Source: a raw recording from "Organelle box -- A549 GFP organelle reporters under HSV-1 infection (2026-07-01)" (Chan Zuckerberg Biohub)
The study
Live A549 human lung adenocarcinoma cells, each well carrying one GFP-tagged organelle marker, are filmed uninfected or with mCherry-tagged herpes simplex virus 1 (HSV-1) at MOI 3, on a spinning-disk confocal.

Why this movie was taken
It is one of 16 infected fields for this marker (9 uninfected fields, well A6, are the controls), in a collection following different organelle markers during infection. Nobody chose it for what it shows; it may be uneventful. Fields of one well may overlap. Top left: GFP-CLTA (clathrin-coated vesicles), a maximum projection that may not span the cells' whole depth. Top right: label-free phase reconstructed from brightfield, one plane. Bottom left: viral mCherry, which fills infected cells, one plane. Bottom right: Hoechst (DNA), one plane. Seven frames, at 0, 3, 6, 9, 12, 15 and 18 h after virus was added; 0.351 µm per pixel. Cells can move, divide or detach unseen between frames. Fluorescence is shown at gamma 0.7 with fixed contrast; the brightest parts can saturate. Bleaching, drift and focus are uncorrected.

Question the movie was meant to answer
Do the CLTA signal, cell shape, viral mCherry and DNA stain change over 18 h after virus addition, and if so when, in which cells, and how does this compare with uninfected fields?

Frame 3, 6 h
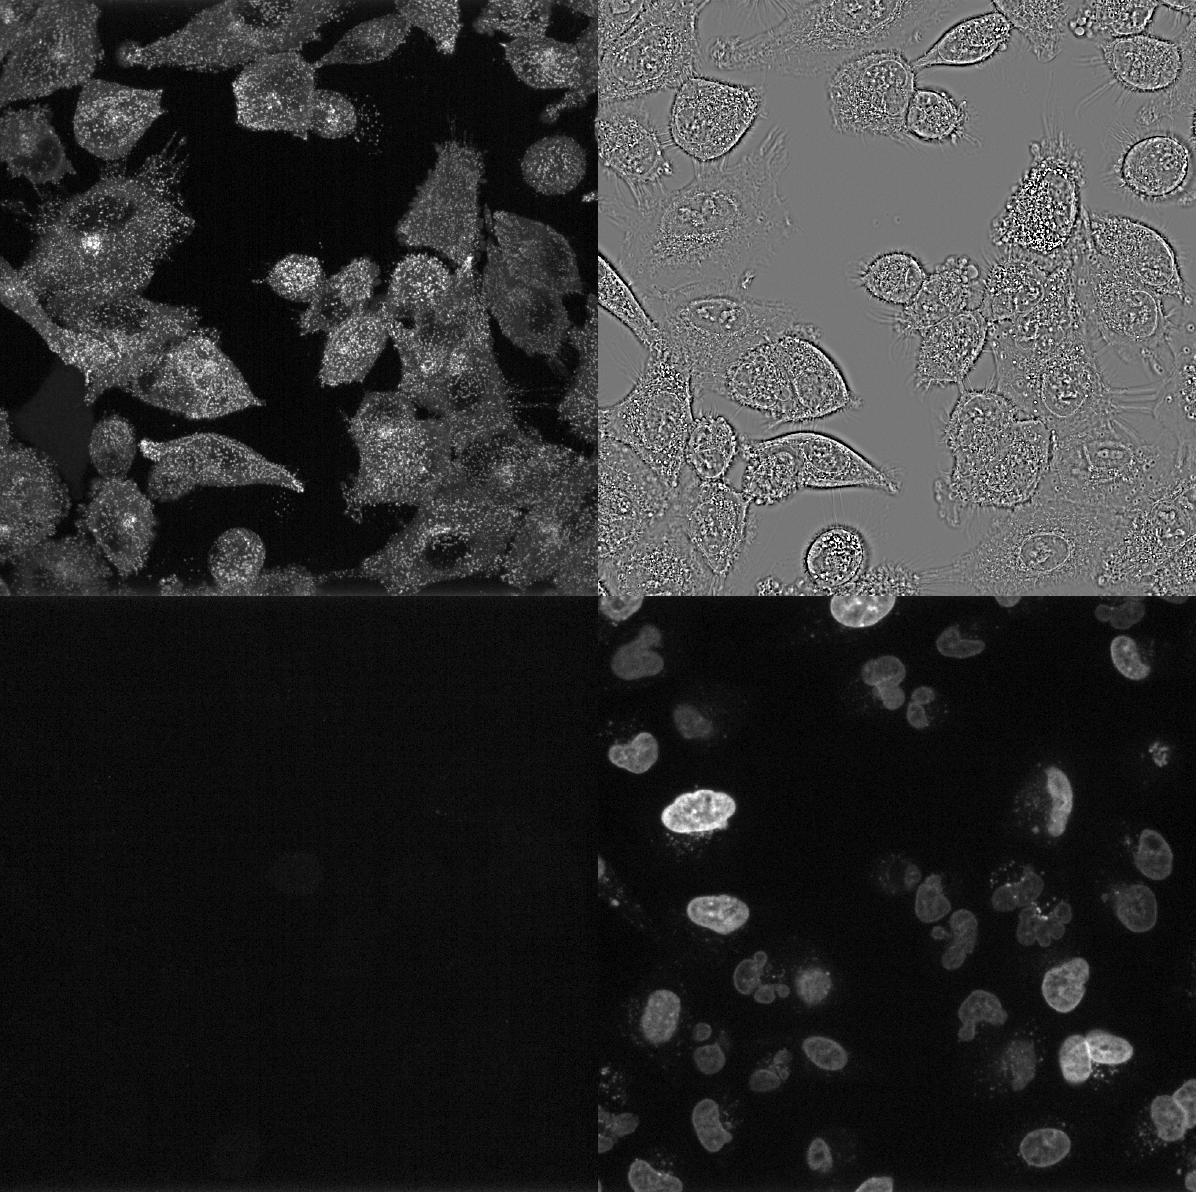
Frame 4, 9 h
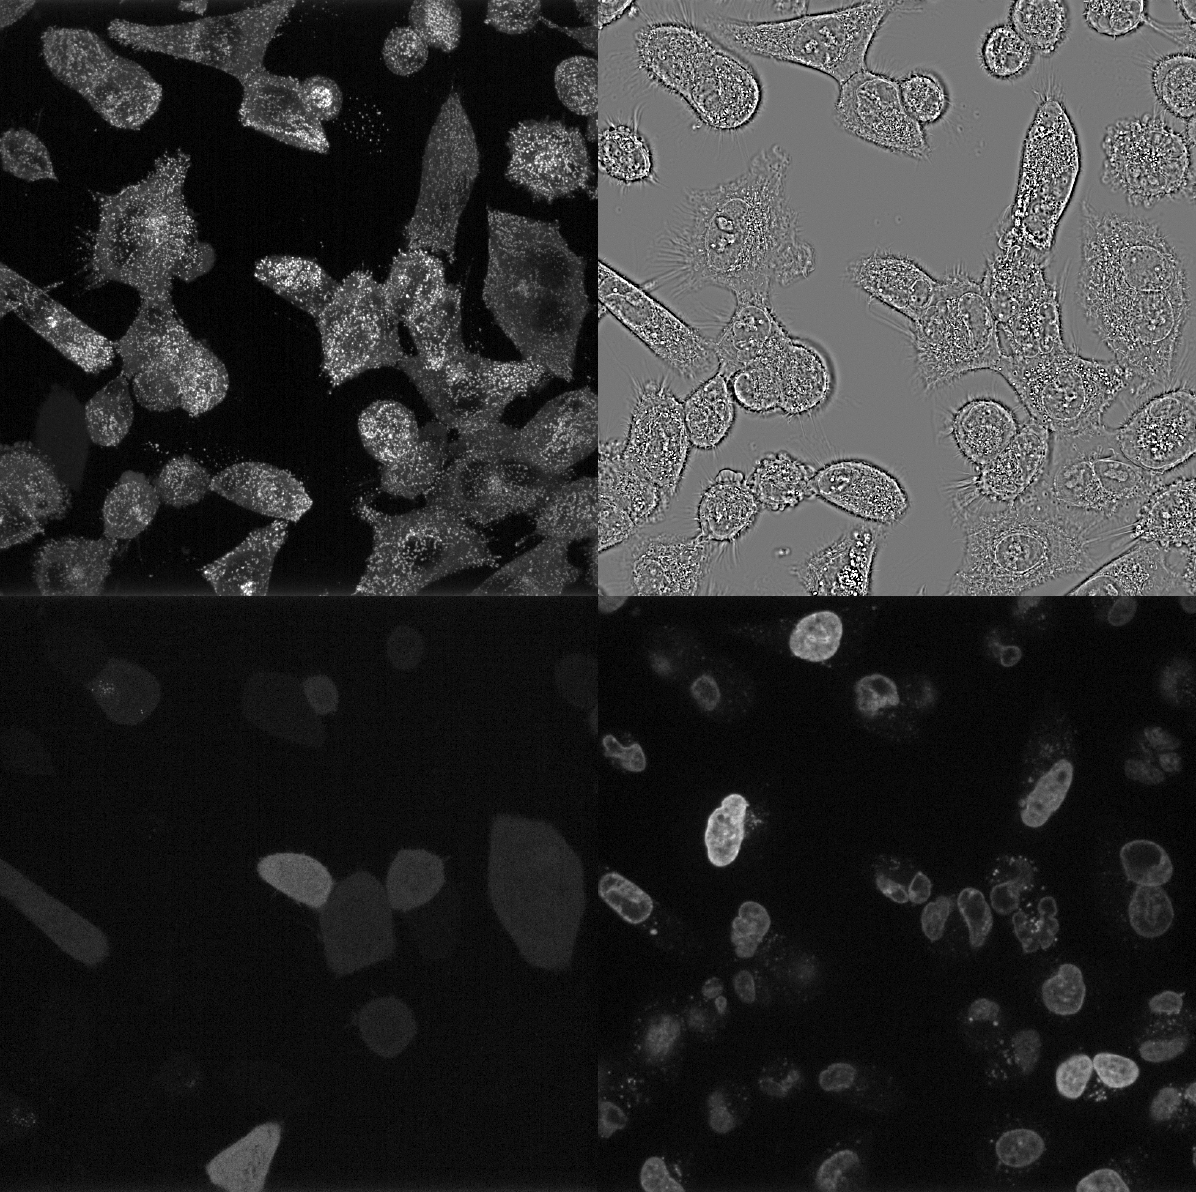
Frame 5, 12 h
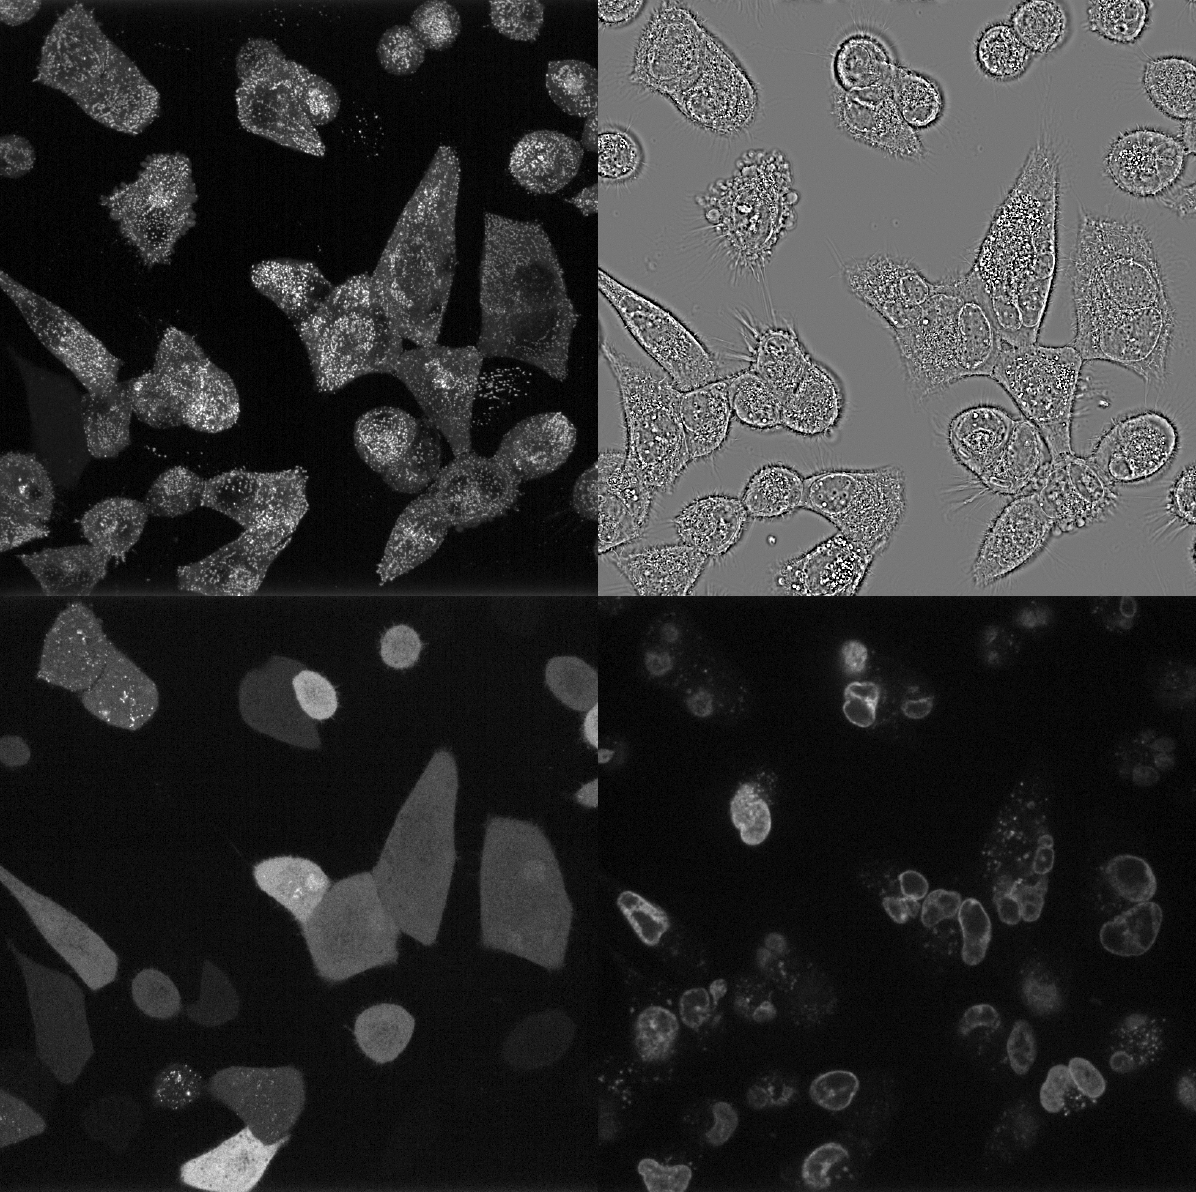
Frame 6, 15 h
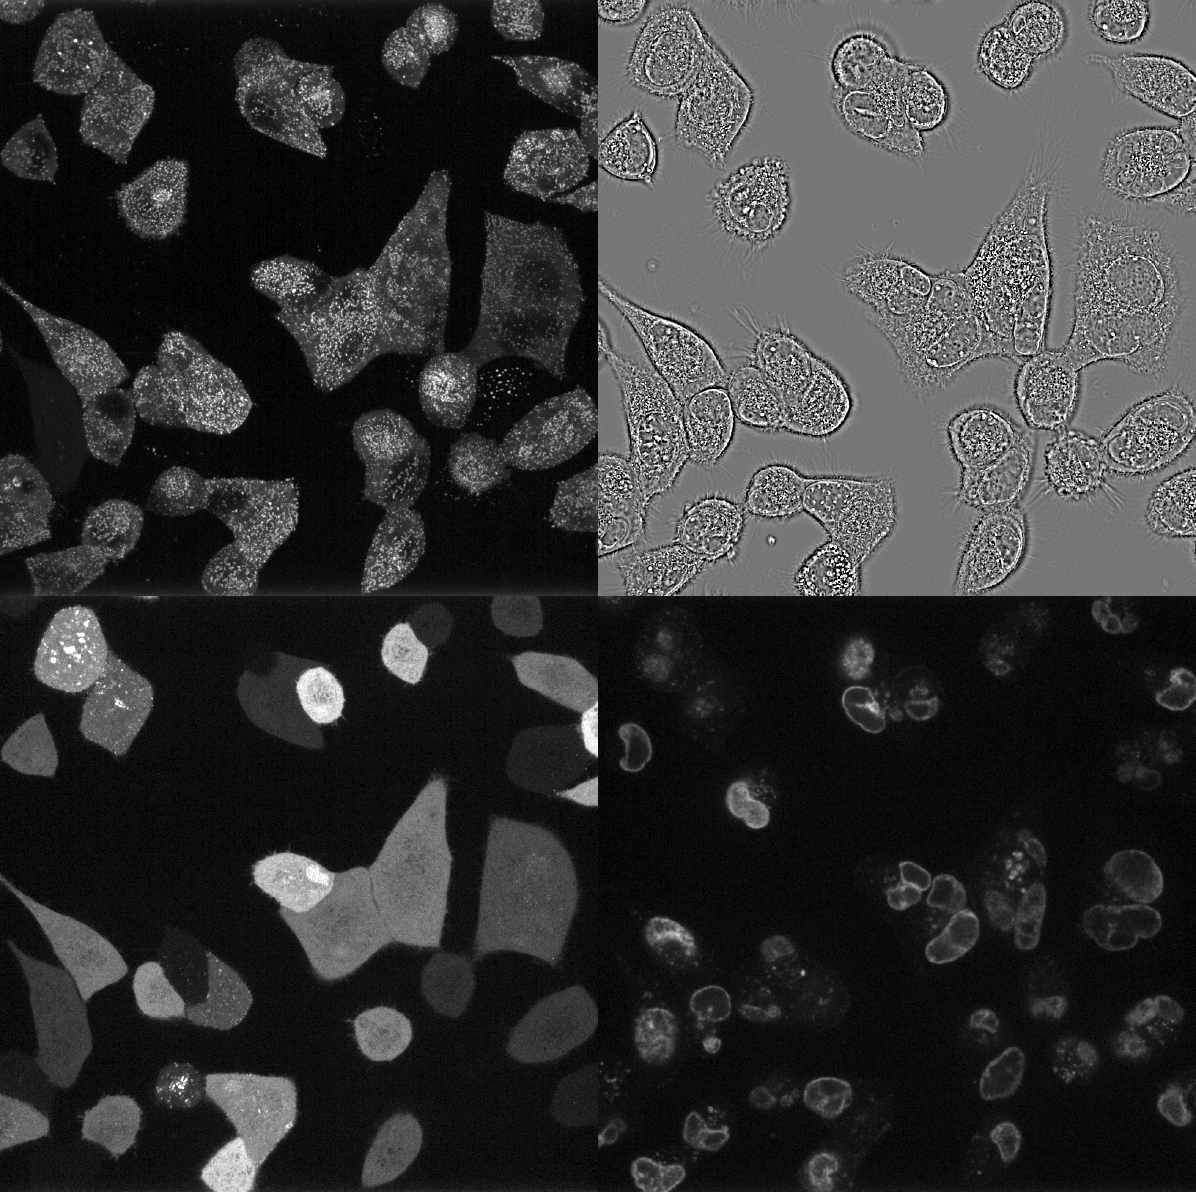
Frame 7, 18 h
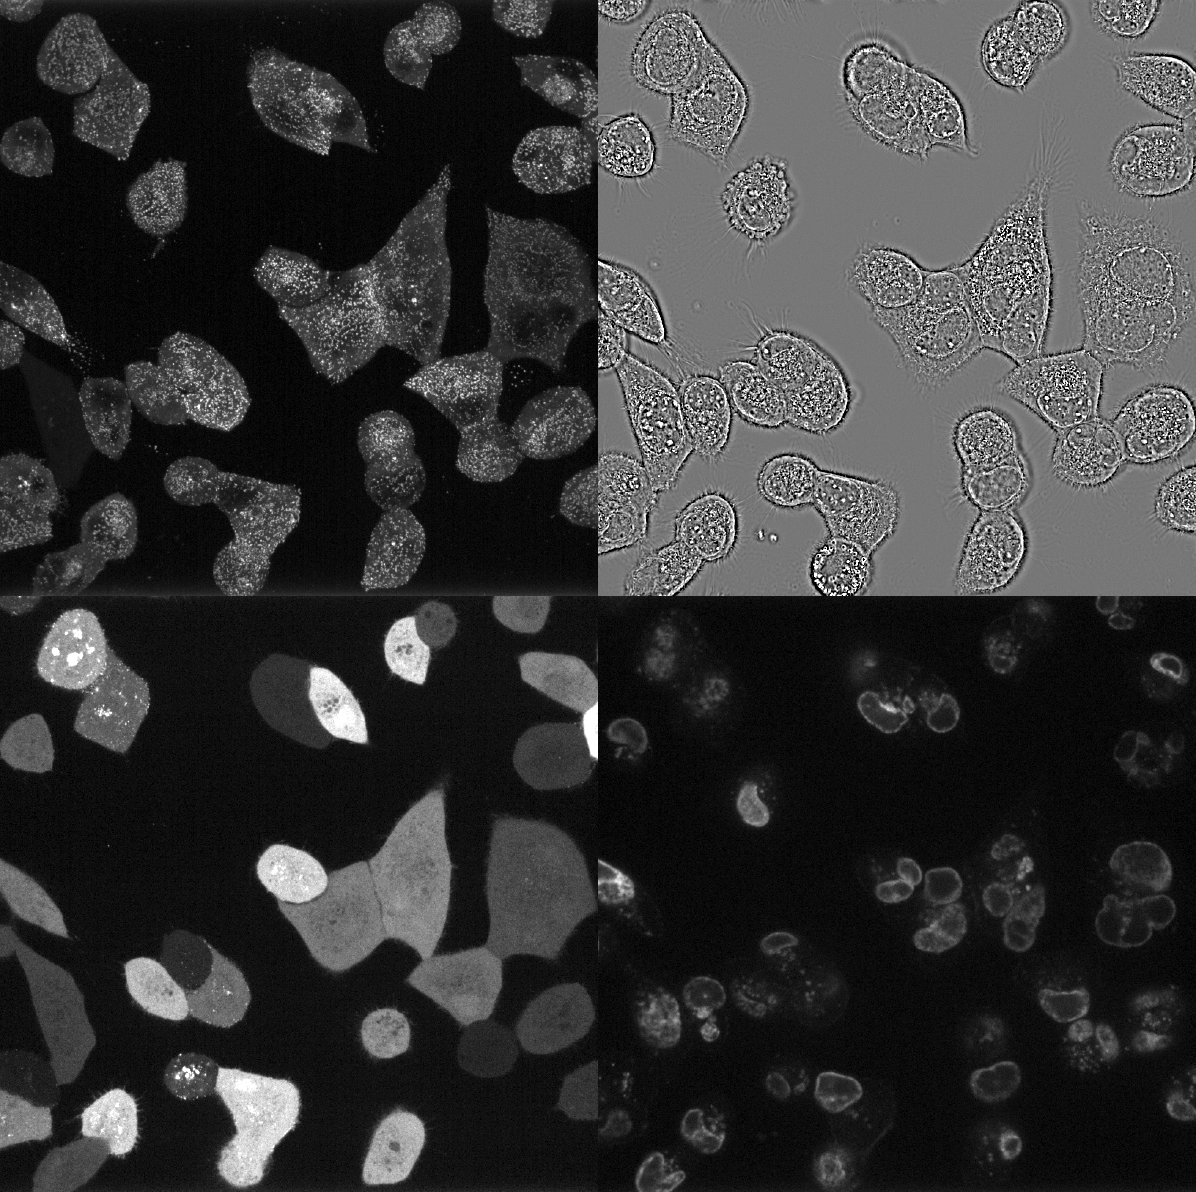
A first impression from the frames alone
Viral mCherry specks give way to a few large bright bodies in one cell while its neighbour keeps mainly small specks. Seen: both cells of the pair contain mCherry specks (the lower one from 9 h). By 15 h the rounded cell holds large, very bright bodies, and at 18 h they are fewer and larger. The neighbour, with similar diffuse mCherry at first, keeps mainly small ones. Most other expressing cells, including much brighter ones, stay diffuse, so expression level alone does not explain the bodies. Inference: they could be coalescing protein aggregates, lysosomal or autophagic accumulation of acid-resistant mCherry, or viral assemblies. Coalescence is likely but not tracked at 3 h sampling, and rounding could bring more bodies into one plane.

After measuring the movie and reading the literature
Viral red specks in a minority of cells
In 18 of 125 segmented red-labelled regions from four infected fields at 18 h, the viral red label formed six or more detected specks instead of only a smooth fill, and in 4 of 5 closely examined, hand-picked cells the specks were densest over the nucleus in at least one frame, though not in the cell first pointed out; what the specks are made of is untested.

The tests that would decide this could not be run: the record does not name what mCherry is attached to, and there is no lysosome or capsid stain, no z-stack and no interval shorter than 3 h. My test of whether brightness explains the specks failed its control, because the detector scored zero in bright cells where specks are visible.

What is seen in the named cell is limited but real. From 15 to 18 h its specks fall from 26 to 17 peaks, its largest body grows from 77 to 158 pixels, and the total changes little (313 to 365 pixels). That is compatible with merging, in one cell over two frames. The mCherry panel is a single slice, not a projection or an average, so a shift of plane could change which bodies appear. Clipping at the display limit (5% then 9% of the cell), image reduction and slight shrinkage could enlarge or join them. These are plausible contributors to the growth. They do not readily explain specks present in all four infected fields and absent from two uninfected ones. The neighbour also gathers a cluster, with a largest connected body of 137 pixels, so the contrast was overstated.

Specks are a minority feature: 18 of 125 regions at 18 h had six or more, an undercount. Three of three other infected fields show them, all from the same well.

Location is the more informative result. HSV-1 assembles capsids in the nucleus. In 4 of 5 hand-picked cells speck density was highest over the nucleus in at least one frame, most clearly at 9 h in the named cell's neighbour, with 10 of 13 peaks inside. Pooled over regions, 15 of 17 had more nuclear specks than area predicts at 15 h and 15 of 17 at 18 h. Against this, 12 h showed nothing (9 of 17, p=0.93), the main field alone showed no excess at 15 or 18 h, the other2 field none and the other4 field a deficit at 9 h, and the named cell itself no preference. The Hoechst and mCherry planes may differ, so overlying cytoplasmic specks are not excluded.

The closest opened work is PMC3432071, where tagged VP26 gives nuclear specks and aggregates. I infer viral structural material in a minority of cells at about 45%. Lysosomal accumulation (20%) and free-mCherry aggregation (15%) remain open. That most regions look diffuse speaks against a simple capsid tag; a mixed stock would reconcile this but is untested. In one other cell large bodies gave way to small specks, so growth is not general.

The result is best used as a caution that this reporter does not always fill cells smoothly. Naming the construct, VP5 and lysosome staining, and z-stacks would decide it.

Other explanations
1. Lysosomal or autophagic accumulation (about 20%): fits perinuclear clusters (other3) and the named cell. Against: specks over Hoechst-rimmed nuclei in the 4 cells; but if Hoechst and mCherry planes differ, overlying cytoplasmic vesicles could mimic this. No lysosome stain.
2. Aggregation of free mCherry (about 15%): fits round bodies. The expression argument against it failed its control; only 1 dim speckled cell remains, plus diffuse middling cells.
3. Label recruited to other nuclear bodies, viral or host (about 10%): fits nuclear specks; edge specks seen by eye in 2 cells fit poorly.
4. Mixed or unidentified causes, including specks from neighbouring cells' virus (about 10%).
Artefact as a contributor to the named cell's growth: about 50% (clipping, focal plane, shrinkage). Autofluorescence as the source of the specks is disfavoured: uninfected frames have 0-2 peaks above 25 grey and 0 h infected frames 0-2; infected 18 h frames have 281-449, though that number also includes noise in bright cells. GFP bleed-through: no coincidence with bright CLTA spots by eye only.

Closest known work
Nearest opened: PMC3432071. Tagged VP26 in HSV-1 gives single nuclear capsids, grainy nuclei, then nuclear aggregates, plus cytoplasmic particles; the aggregates hold capsid proteins but often no capsids. Prominent aggregates in 25% of nuclei at 6 h and 70% by 10 h for a GFP-VP26 strain, and in a few nuclei at 12 h for the parental virus. Same: specks and large bodies over nuclei. Different: fixed cells and a known tag; here live A549, unnamed construct, a minority of regions.
PMC4664988 (excerpts opened): capsid-protein aggregates ('assemblons') depend on tag and expression; fluorescent inserts can recombine.
Not opened, abstracts only: PMC2913958 (nuclear capsid aggregation), PMC10883806 (particles at preferred exit sites), PMC13399571 (mCherry entering nuclei).
Left as new: only that a virus described as cell-filling shows specks in 18 of 125 regions here; no new mechanism.

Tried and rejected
Checks: thresholds and segmentation failed; numbers not used. A check: detector misses specks in bright cells and excludes the outer 5 px, so speckled regions are undercounted and expression independence is withdrawn. A check: nuclear preference not found in the named upper cell, nor pooled at 12 h. Registration: CLTA and mCherry agree within 2 px; Hoechst alignment was judged by eye. Withdrawn after checking: that speckling starts early and is independent of expression, and that specks line cell edges generally (seen by eye in two cells, not measured).

